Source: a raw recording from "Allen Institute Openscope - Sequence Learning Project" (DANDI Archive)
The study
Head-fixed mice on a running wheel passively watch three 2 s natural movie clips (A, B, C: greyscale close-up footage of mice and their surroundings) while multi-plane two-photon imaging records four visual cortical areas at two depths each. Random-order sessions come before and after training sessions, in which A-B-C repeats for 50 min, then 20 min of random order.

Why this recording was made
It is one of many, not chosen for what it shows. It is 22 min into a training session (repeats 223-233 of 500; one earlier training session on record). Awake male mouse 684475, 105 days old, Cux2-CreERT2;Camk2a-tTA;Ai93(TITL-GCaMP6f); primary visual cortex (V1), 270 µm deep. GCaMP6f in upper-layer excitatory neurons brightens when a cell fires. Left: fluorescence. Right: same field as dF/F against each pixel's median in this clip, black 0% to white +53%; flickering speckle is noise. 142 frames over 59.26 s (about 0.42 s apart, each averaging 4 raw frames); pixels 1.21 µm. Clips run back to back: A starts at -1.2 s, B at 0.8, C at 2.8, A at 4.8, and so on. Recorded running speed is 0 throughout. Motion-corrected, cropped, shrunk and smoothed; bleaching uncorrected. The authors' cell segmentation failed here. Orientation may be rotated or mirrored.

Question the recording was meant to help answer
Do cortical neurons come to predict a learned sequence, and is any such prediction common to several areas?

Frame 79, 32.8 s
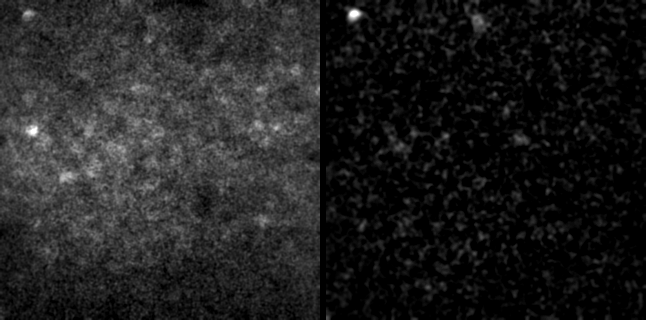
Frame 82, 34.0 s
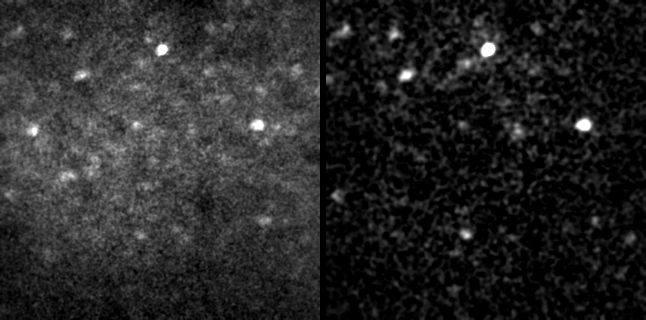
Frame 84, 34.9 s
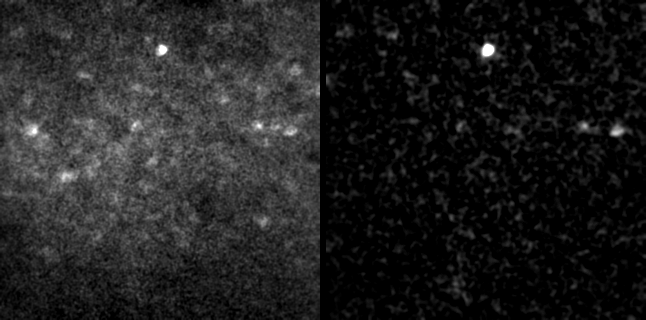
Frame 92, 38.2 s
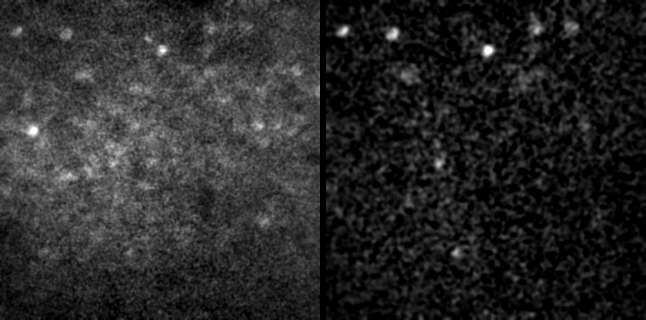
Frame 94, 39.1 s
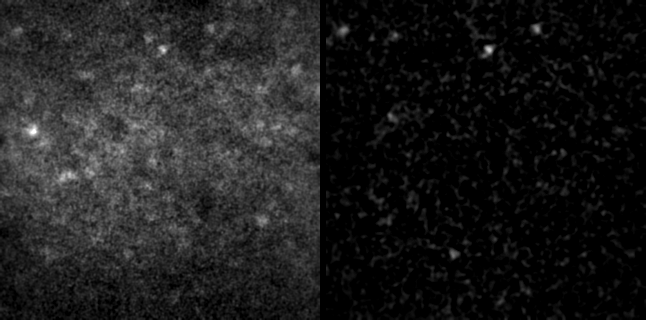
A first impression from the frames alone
A late-C ensemble reassembles in two consecutive passes, within a bout shared by several cells. Seen: at 34.0 s (1.2 s into C) and 40.3 s (1.5 s into C) active somata appear at about five of the same positions: the corner soma, a cell inward of it, the persistent neuron, a far-flank neuron and probably one weaker neighbour. At 22.3 s in the previously sampled C, and at 46-47 and 52 s in later ones, other cells are active. The corner soma is also raised at 33.6, 35.3, 38.2-39.1 and 42.0 s, so the long bout described in the notes was not confined to one neuron. Almost all the strong cells lie in one band, while the lower half is nearly silent at 40.3 s. Inference: a subnetwork may enter a raised-excitability state for about 10 s, and C then ignites it; shared gaze or arousal could do the same. The notes treat persistence as a single-cell feature and do not describe this ensemble repeat.

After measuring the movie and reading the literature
Some cells re-fire one film loop apart
During a ten-second spell of raised activity, 10 of the 17 mouse visual-cortex cells that fired in one showing of a looping film clip fired again in its next showing, which is best explained by the film driving them; why they were so active just then is unknown.

Two things come first. Pupil and gaze are not available, so the cause of this event is untested. It is also one event, chosen after viewing, in one minute of one mouse.

Seen: of 17 cells active in the C clip at 32.9 s, 10 are active again in the next C. Four of the ten are slow cells, led by (51,161), raised through much of 33-43 s whichever clip is playing. With these and a fifth slow cell set aside, 6 of 13 and 15 cells are shared, and five are silent in between. Peaks come 1.0-1.5 s into C, so mid rather than late C. A different group fires early in the two following A clips. Background, registration and dimming checks show no focus shift, and frame averaging cannot produce a six-second repeat.

The repeat follows the film. Inside the spell, similarity peaks at 14 frames (0.24) and is near 0.04-0.05 at 11 and 17, where a loop is 14.3 frames. Shuffles that preserve the overall rate, or move events by at most five frames, rarely or never reproduce the peak or the six shared cells. The same test finds loop locking in all three other training movies and not in the random-order one. It also finds it outside the spell. Film-locked firing is thus the common condition, not something the spell creates.

Several measurements weigh against a special ensemble. Compared only with bout-active cells, the six shared C cells are not significant (p=0.21), and the shared count falls at higher thresholds. Another pair, A at 47 and 53 s, overlaps by a larger fraction (0.53 versus 0.44). Three of the 17 cells also fired in the preceding C. The apparent upper band is largely the slow cells. Two days later the ensemble is mostly silent in the same field.

What remains unusual is the spell: 6.8 and 5.9 active cells per frame in two loops, against 1.6-4.2 elsewhere; without slow cells the excess is weaker (p=0.037). Only 1 of the 17 cells fired in another busy C, which a uniform gain would not predict. I infer a slow change in responsiveness, with gaze the main rival. A bout-limited repeat appears in 0 of 4 other movies.

The record names no paper and none was found. The nearest paper opened, Xia et al. (PMC8397750), already describes time-precise V1 film episodes with variable gain; Sadeh and Clopath (PMC9481246) tie repeat similarity to state. What is left as new is a single short spell of unknown cause.

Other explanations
1. Gaze or eye position changed for ~10 s. For: cell set differs from other C passes. Against: (51,161) stays active across A, B and C. No eye data; 0.3.
2. Global arousal. For: rate rises in all thirds of the field. Against: running 0, 1 of 17 cells in another busy C. A possible form of the best explanation; untested.
3. Ensemble re-igniting independently of the film, as the reader's subnetwork idea could imply. Against: loop period, separate A group, locking outside the bout. 0.04.
4. Chance from many cells being active. For: bout-active hypergeometric p=0.21 without slow cells, and choice after viewing. Against: rate-preserving and jitter shuffles. 0.05.
5. Axial motion, registration, projection. Against: a check. 0.01.

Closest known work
Nearest: PMC8397750 (Xia 2021; opened, passages). Same: mouse V1 L2/3, repeated natural movies, sparse episodes precise in time and variable in gain, overlapping across neurons. Differs: weeks, trial averages. Left as new: one ~10 s, two-loop spell seen in single trials, of unknown cause.
PMC9481246 (Sadeh & Clopath 2022; opened, passages): similarity between natural-movie repeats depends on pupil and behavioural state. Differs: spikes, 30 s movie.
PMC4534383 (Lin 2015; opened, passages): shared multiplicative gain plus cell-specific offset. Same: offset-like slow cells with stimulus-locked ones. Differs: gratings, spikes.
PMC10849505 (opened, passages): V1 sequence training; similarity between responses to one stimulus declines with separation. Differs: whole session, no bout in passages read.
PMC8376248 (opened, passages): V1 ensembles, some present in one session only. Differs: no film loop.
PMC7728401 (opened, passages): sparse latent factors on distinct neurons adding to evoked activity.

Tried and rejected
- Band restriction: mostly four slow cells.
- Uniqueness of the pass pair: another pair (A 47/53 s) overlaps by a larger fraction. The chosen pair's cosine has p 0.02-0.03, but the largest cosine over passes 0.20-0.57.
- Circular shift as a null for loop rhythm: fails on the positive controls; replaced by event placement.
- Stable C tuning across days: not found; (76,78) similar for B and C, (86,55) largest in B in the random session; position transfer approximate.
- B at 37 s: 5 and 7 of its 8 cells overlap the two C sets, so slow cells were removed from later tests.
- In other6, no single window stands out (p 0.08-0.12), only locking over the whole clip.

